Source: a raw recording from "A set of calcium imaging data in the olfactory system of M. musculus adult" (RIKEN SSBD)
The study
In vivo two-photon GCaMP imaging of the adult mouse olfactory system (sensory neurons, their terminals in glomeruli, and mitral/tufted cells), comparing activity during nasal airflow and during odors at several dilutions.

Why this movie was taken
One recording of a series giving odor mixtures under periodic or continuous airflow. Here the olfactory bulb of a living mouse is filmed, with signal from mitral/tufted cells (dendrites in glomeruli, inferred; GCaMP variant not recorded). The odor is amyl acetate + valeraldehyde 'AAval' 1:100000 (read from the file label; proportions unknown). Airflow is periodic, one artificial sniff per 0.6 s (inferred). No stimulus or breathing trace exists; onset of the first of six presentations, about 48 s, is only inferred from signal timing in sampled trials of the series. Both panels show the same 509 x 24 µm strip, 0.66 µm per pixel. Top: gray fluorescence, fixed contrast, lightly smoothed. Bottom: dF/F against the mean of 41-46 s, 4 µm blur: black no change, red +30%, yellow +80%, white +150% or more, blue -25%, cyan -50%. 188 frames, 0.106 s apart, each the mean of 3 scans, cover 41.0-60.8 s of 315 s. No motion or bleaching correction.

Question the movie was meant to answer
Does fluorescence change along the strip during sniff-like airflow and around the inferred odor time, and if so where, when and in which direction?

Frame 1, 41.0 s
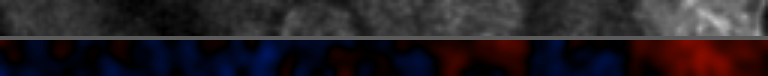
The strip crosses several glomeruli of the olfactory bulb, the neuropil balls where sensory axons carrying one type of odorant receptor release glutamate onto the apical tufts of mitral and tufted cells. The GCaMP signal probably comes from those tufts, so it reports calcium entering the bulb's output neurons through synaptic receptors and voltage-gated channels, after shaping by local inhibitory interneurons. From other work, airflow alone can drive this pathway, partly because sensory neurons respond to mechanical force as well as odor, to a degree that varies between glomeruli (PMC7378796, PMC13116878). The experiment asks how a dilute ester-aldehyde mixture changes activity already paced by artificial sniffs.

At this moment, about 7 s before the inferred odor onset, the bulb is not uniformly at rest. The glomerulus at one end, with the highest fluorescence and resolvable bright dendrite-like strands, averages about 10% above its own 41–46 s mean and reaches 15–18% at its center. A patch about 60 µm wide, part of the large middle glomerulus, is only about 4% up. Most other neuropil is within a few percent of its mean. Because the clear rise fills one glomerulus-sized domain, I suspect that these tufts are caught near the calcium peak of an airflow cycle. One frame cannot separate that from spontaneous bursting, and the reference mean itself includes any sniff-driven activity.

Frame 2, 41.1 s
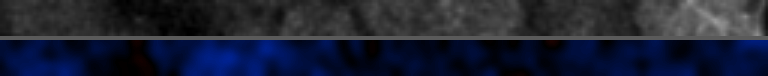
The tufts in the end glomerulus have lost their excess signal within a single 0.1 s frame, falling from about 10% above its mean to 5% below it, while the faintly raised patch in the middle glomerulus drops with it. Taken alone, this would fit calcium being cleared by pumps and exchangers once sensory input pauses between sniffs, perhaps helped by inhibition from periglomerular cells.

Two features keep calcium clearance from being the only candidate. The fall is fast for the indicator: half-decays of roughly 0.14–0.28 s have been measured for several GCaMP variants in fly visual neurons (PMC10060165), and the variant here is unknown. The decline also spans nearly the whole strip, including neuropil that had not been raised, so a small tissue movement in depth or another shared fluorescence loss could contribute. A pause in input reaching many glomeruli together would look the same. The deepest dip, to about 10% below the mean, is in moderately dim neuropil rather than in the darkest part of the strip, so noise alone does not explain it.

The airflow-peak reading still needs the rise to return about every 0.6 s in the same glomeruli.

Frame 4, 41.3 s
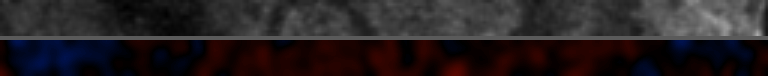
The bulb's output tufts show no clear glomerulus-specific response here. The end glomerulus first sinks further, to about 14% below its mean, and returns close to the mean one frame later. Over that last 0.1 s, the neuropil through the middle of the strip goes from about 3% below its mean to 3–5% above, while the opposite end stays about 4% low.

A shared calcium rise from a new sniff is possible, since in other work glomeruli lock to different phases of breathing (PMC7378796). The rise crosses glomeruli and the dimmer tissue between them alike, as expected if airflow drives many receptor types weakly at once, but also if the tissue shifts slightly in depth. The bright dendrite-like strand stays in place along the strip to within about half a micrometre, so sideways tissue movement is too small to explain the swing. The choice between weak airflow-driven calcium and a small focus change depends on whether a 0.6 s rhythm appears.

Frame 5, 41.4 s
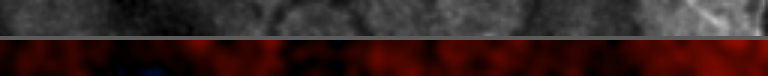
The mitral/tufted tufts in the end glomerulus brighten again, from just below their own mean to about 12% above it in 0.1 s, as part of a rise that now spans most of the strip. The middle glomerulus is about 8% up, the opposite end has gone from below its mean to about 5% above, and even the dim gap beside the end glomerulus is about 4% up. That is the pattern expected if one airflow pulse excites several receptor types together, so that axons release glutamate in many glomeruli at once, most effectively in the strand-bearing one. Recovery about 0.4 s after the first raised frame could be the upstroke of the next 0.6 s sniff, but a single return does not establish that rhythm.

The dendrite-like strand has not moved measurably along the strip, so any contribution from movement would have to come from a small change in depth. With odor still inferred to be over 6 s away, this is not an odor response.

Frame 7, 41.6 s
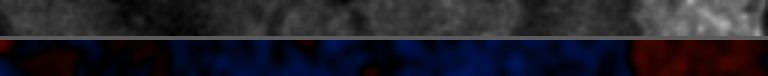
The end glomerulus's tufts carry a calcium rise that outlasts the one shared across the bulb. They climb to about 15% above their mean at 41.5 s, while the middle glomerulus has already slipped from 8% back to baseline. They then fall to about 6% above as the middle neuropil dips about 4% below its mean. The remaining excess ends sharply at the glomerular border, as expected if one receptor type's axons drive a shared set of tufts later, or for longer, than their neighbors.

The last drop spans almost the whole strip within 0.1 s, so a shared pause in airflow-driven input, with or without a small focus change, probably accompanies calcium clearance. The two high points in the end glomerulus, at 41.0 and 41.5 s, are close to one 0.6 s sniff apart, which modestly favors airflow pacing, though one interval cannot prove it.

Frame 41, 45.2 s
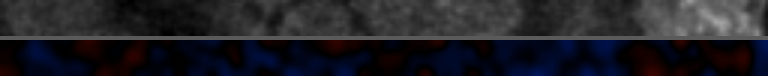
The mitral/tufted tufts are in the same baseline state as 3.6 s earlier, having passed through six cycles with no lasting gain or loss of calcium, as expected about 3 s before the inferred odor onset.

The cycles recur every 0.6 s, which single frames could not show, and the end glomerulus swings most, from about 12–15% below its mean to 7–16% above. In the latest cycle it sinks to 15% below at 44.8 s. By 44.9 s the middle glomerulus has risen to about 11% above its mean, and that rise stops at the end glomerulus's border. The middle peaks at about 13% at 45.0 s; the end glomerulus reaches only 6–7% at 45.0–45.1 s, and everything is near baseline by 45.2 s. The lag, about 0.1 s, is present in each block of cycles so far. A regular, border-respecting lag favors airflow-driven input, with receptor-specific sensory drive or local inhibition probably setting each glomerulus's phase.

A sister recording of the same strip under continuous airflow lacks this 0.6 s swing, which argues against heartbeat or the animal's own breathing as its source. The strand still blurs somewhat at the trough and sharpens near the peak, so a small airflow-locked change in depth may add to it.

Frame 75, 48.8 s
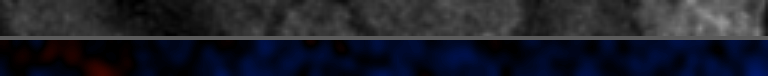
The output tufts are still following the airflow cycle, with no recognizable odor response about 0.8 s after the inferred onset. The end glomerulus falls from about 9% above its mean at 48.1 s to 14% below at 48.4 s. The middle glomerulus and the dim neuropil beside it rise to about 5–8% above theirs by 48.5 s, while the end glomerulus is still low. It recovers only to about 3% above at 48.6 s, and most of the strip is slightly below its mean by 48.8 s.

The end glomerulus's troughs at about 41.2, 44.8 and 48.4 s lie 3.6 s apart, or six 0.6 s sniffs, and the cycles between them are regular, which strengthens the case for airflow pacing. Its lag of about 0.1 s recurs too, although the strand's blurring at the trough still allows some movement in depth. Its peaks have become slightly smaller than the 15% seen in several of the first cycles, perhaps through slow adaptation, drift or bleaching; the last one is the weakest. The odor may not yet have reached the epithelium, or may be too dilute to recruit these glomeruli's receptors strongly.

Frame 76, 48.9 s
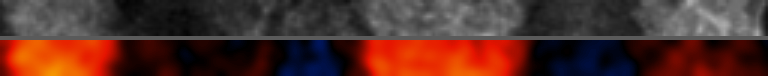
The bulb has probably begun its odor response: two separate glomeruli switch on together within 0.1 s, about 0.9 s after the inferred onset. Tufts in the glomerulus at the far end from the bright strand jump from near their mean to almost 50% above it. Those in a middle glomerulus roughly 105 µm wide go from slightly below to nearly 40% above. Both rises far exceed those glomeruli's own airflow peaks, about 10–13%, and stop at the glomerular borders, while intervening neuropil stays near or slightly below its mean. Movement cannot readily explain so selective a gain.

The likely cause is synchronous glutamate release from axons whose receptors bind the mixture, although which component each prefers is unknown. The strand-bearing glomerulus gains only to about 10%, within its airflow range. Low signal in the unresponsive glomeruli predates this frame, so it does not show new lateral inhibition.

My suggestion that the odor might be too dilute now looks unlikely for these two glomeruli, but sustained or repeated activation is still untested.

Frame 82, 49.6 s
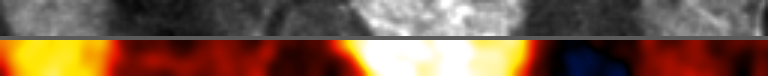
The odor response becomes strong and diverges between glomeruli: some hold their calcium while another lets most of it go. By 49.0 s the middle glomerulus's tufts reach the display ceiling of 150% or more, hiding their true peak. The far-end tufts peak near 115% at 49.2 s, and the strand-bearing glomerulus peaks in the same frame at about 70%, then drops to about 15% by 49.5 s. That pulse is several times its airflow peaks; its rise began with the others, trailing the far end by less than one frame.

The middle tufts stay high throughout, slipping only to about 140%, probably because their receptors bind the mixture better and GCaMP has not decayed before the next sniff. Weaker input or stronger local inhibition could explain the strand-bearing glomerulus's faster fall. The far-end tufts dip to about 65% at 49.5 s and rebound to 80%, an early hint of the next sniff. The neighboring gap stays within a few percent of baseline, whereas other dim neuropil and the small glomerulus beside the middle one briefly gain 25–40%, then fall to 10–17%, perhaps from weaker input of their own or from out-of-focus light.

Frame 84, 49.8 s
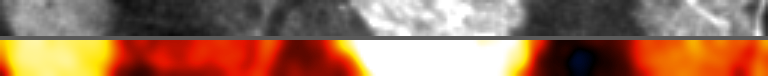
A second odor-laden sniff now seems to drive the output tufts again, and it reaches the glomeruli at slightly different times. The far-end tufts, already rebounding at 49.6 s, climb from about 80% to nearly 115% by 49.7 s. The strand-bearing tufts make their main jump one frame later than that rebound began, from about 15% to 44%, then reach about 48% at 49.8 s. This rise comes about 0.6 s after their 49.2 s peak, so their earlier pulse is better read as one of a pair of sniff-locked bursts that largely clear between sniffs, though the new one is smaller.

The middle glomerulus had slipped under the display ceiling in places and refills to it, so it is probably also re-driven each sniff, on top of calcium that has not cleared between them. Dimmer neuropil and the small glomerulus beside the middle one rise again as well, to about 20–30%. The adjacent gap gains only about 5% and stays near baseline, and the strand's sharpness hardly changes, so focus cannot explain the rise.

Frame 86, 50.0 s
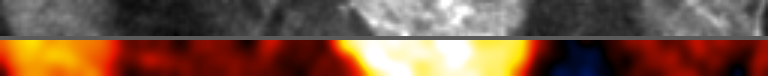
The output tufts are coming down from the second odor-laden sniff, and each responsive glomerulus keeps a different amount of calcium. The strand-bearing tufts stop at about 48% at 49.8 s, below their first burst of about 70%, then drop to about 13% by 50.0 s. The far-end tufts fall from nearly 110% to about 60%. A rise and fall again about 0.6 s after the first supports sniff-locked drive. The smaller second burst could reflect receptor adaptation, synaptic depression or feedback inhibition, but two bursts cannot show a trend.

The middle glomerulus now drops off the display ceiling over much of its area, averaging roughly 130%, while some clumps stay at it. Its response therefore does decline between sniffs, perhaps unevenly among its tufts.

Calcium clearance probably dominates, since the strand keeps its contrast against its surroundings as both dim. The unresponsive gap slips only from about 3% above its mean to about 1% below, a change no larger than its airflow swing, so it gives no evidence of inhibition.

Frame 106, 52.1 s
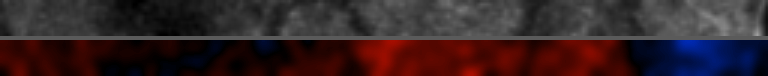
The bulb's output neurons have left the odor-driven state, and the strand-bearing glomerulus did so through a spell of suppressed signal. No third odor burst follows. Its tufts fall below their mean at 50.1 s and stay about 10–20% below until 50.9 s, with no airflow peak near 50.5 s, when one was due; they return to about 3% above only at 51.1 s. Receptor adaptation or feedback inhibition recruited by the bursts could silence that sniff. The strand also loses contrast during this dip, so a change in depth may deepen it. The adjacent gap does the opposite: flat during the odor, it rises to about 12–14% at 50.3–50.4 s, somewhat above its airflow peaks of up to 10%, which could be release from inhibition or just a strong sniff.

The middle glomerulus clears more slowly, from about 130% at 50.0 s through 30% at 50.5 s to swings of about 3–17% from 51.3 s. The far-end tufts fall from about 60% to within 10% of their mean by 50.5 s. Odor has probably cleared from the epithelium, letting receptor currents and glutamate release subside and pumps restore calcium.

Airflow cycling is back in the strand-bearing glomerulus at a lower level: peaks near 2% at 51.7 s and a trough of 18–20% below at 51.4 and 52.0 s. The last trough comes 3.6 s after the 48.4 s one, so sniff timing persists.

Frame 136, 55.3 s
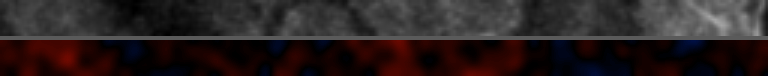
The bulb's output neurons remain in airflow-paced cycling three seconds later, with no renewed odor response and almost no calcium left over from the first. The middle glomerulus's tufts swing from about 3–5% below their mean at 54.9–55.0 s to 13% above at 55.2 s, their pre-odor range, so their airflow drive appears intact. The far-end tufts reach about 7–10%.

The strand-bearing glomerulus still lags slightly: it bottoms out about 18% below its mean at 55.0 s, 3.0 s or five sniffs after its 52.0 s trough, and is still 8% low as the middle rises. Its peaks in this interval run from 1 to 5% in most cycles, but reach 11% at 53.5 s; its troughs are also deeper, 16–20% against 12–15% before the odor. The size of its airflow swing, about 20–25%, is therefore nearly unchanged, and what has changed is the level it swings around, some 5% lower. Lingering inhibition or a fall in resting sensory drive could lower that level without blocking each sniff. Slow drift or local bleaching remains possible, because the peaks were already shrinking before the odor; strip-wide bleaching fits poorly with the preserved middle signal.

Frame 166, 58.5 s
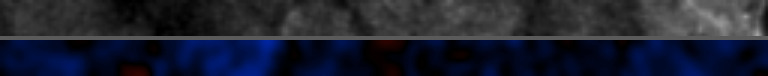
The strand-bearing glomerulus's tufts come back to a pre-odor-sized peak in this cycle, roughly 9 s after the odor bursts. After bottoming out about 12% below their mean at 57.9–58.0 s, they reach about 11% above it at 58.3 s, matching the peaks just before the odor. The cycles between 55.3 and 57.4 s were lower, peaking at 4–7% with troughs near 17–18% below, although 57.7 s already reached 10%. The level around which this glomerulus swings therefore varies from sniff to sniff while the swing itself stays near 25%. A gradual recovery from adaptation or lingering inhibition would fit, but so would ordinary variation, since single high peaks also appeared earlier.

The timing is unchanged: the trough falls 3.0 s, or five sniffs, after the one at 55.0 s, and the middle glomerulus is at about 8% by 58.2 s, while the strand-bearing tufts are only just above their mean. By 58.5 s much of the strip is slightly below its mean, lowest in dim neuropil. No glomerulus shows a renewed odor response.

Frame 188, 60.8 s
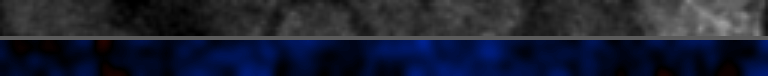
The bulb's output neurons end the sequence still paced by airflow, about 11 s after the last visible odor burst and with no new odor response. The strand-bearing tufts bottom out about 17% below their mean at 60.4 s, 2.4 s or four sniffs after the trough at 58.0 s. They are still 11% low at 60.5 s, when the small glomerulus beside the middle one is already about 7% up, so their lag persists. By 60.8 s most of the strip is slightly below its mean.

The last two cycles are weak, with the strand-bearing tufts peaking only about 3% above their mean at 60.1 and 60.7 s after reaching 10% at 59.4 s, and the middle tufts peaking at only 2% at 60.6 s after a trough of 13% below. Peaks can thus shrink this late without odor, so ordinary sniff-to-sniff variation may explain much of the earlier unevenness as well as adaptation or inhibition does. Slow drift or bleaching could also contribute. The far-end tufts keep peaks of 5–7%, so no loss is shared evenly along the strip.

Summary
Sensory axons carrying one receptor type converge on each glomerulus and excite mitral/tufted tufts, where GCaMP probably reports the resulting calcium. Airflow appears to drive these tufts without odor: all glomeruli cycle every 0.6 s before and after it, most strongly the strand-bearing one, which swings by about 12–13% either side of its mean and lags the middle glomerulus by a little under 0.1 s. Sideways movement stays under about half a micrometre there; a small change in depth may still add to its swings.

At 48.9 s, the far-end and middle glomeruli switch on together, and the strand-bearing glomerulus follows within 0.1 s. The middle tufts reach 150% or more and stay high. The far-end tufts reach about 115% twice, and the strand-bearing tufts fire two bursts, about 70% then 48%. Dimmer neuropil and a small glomerulus gain 20–40%; the adjacent gap barely responds.

After about 50.0 s, the strand-bearing glomerulus falls below its mean for nearly a second before rhythmic peaks return. By 51.7 s the other responders are back near airflow-scale cycling, which continues to 60.8 s. The strand-bearing glomerulus keeps its swing but cycles around a level about 3–6% lower.

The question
The movie answers this largely. Fluorescence changes in both conditions. During airflow, glomeruli average swings of about 5–9%, or 12–13% in the strand-bearing one, above and below their means every 0.6 s. Two recordings of the same strip under continuous airflow almost lack this rhythm, and another periodic one repeats it, so sniff-like airflow is its likely driver. Near the inferred odor time, increases are much larger and glomerulus-specific, in two sniff-timed bursts at about 49.0–50.0 s. A decrease follows in the strand-bearing glomerulus, from 50.1 to 50.9 s, and its later troughs are deeper than before.

Where, when and in which direction are therefore clear. Cause is less secure: there is no stimulus or breathing trace, only one presentation is shown, there is no blank control, and movement is uncorrected. Detector offset was not subtracted, so percentages probably understate true changes, most in dim glomeruli, and should not be ranked closely.

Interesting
1. The strand-bearing glomerulus stays below its mean from about 50.1 to 50.9 s, missing the peak expected near 50.5 s. Feedback inhibition or receptor adaptation could silence one sniff. A similar dip follows the odor in the other periodic recording, where a small peak survives, and a shallower one under continuous airflow. I am confident of the dip but unsure of its cause. Averaging all six presentations, imaging axon terminals and blocking GABA receptors would help. The lower level afterwards is less secure as suppression, because its airflow peaks were already weakening before odor.

2. The strand-bearing glomerulus lags the middle one by about 0.09 s before odor and 0.06 s after it, in every stretch of the record. At odor onset it trails by less than one frame. The airflow lag could reflect receptor sensitivity, epithelial position or inhibition. I am fairly confident of it, because it recurs in the other periodic recording at about 0.05 s, but it is shorter than a frame. Faster imaging with a calcium-insensitive marker and a recorded airflow trace would test it.

3. The middle glomerulus holds calcium between odor sniffs while the strand-bearing one largely clears. Stronger receptor binding or prolonged transmitter release could explain this; display saturation and slow GCaMP limit the comparison. The contrast is clear, its mechanism is not. Testing each component at several dilutions, with glutamate imaging, would separate these.

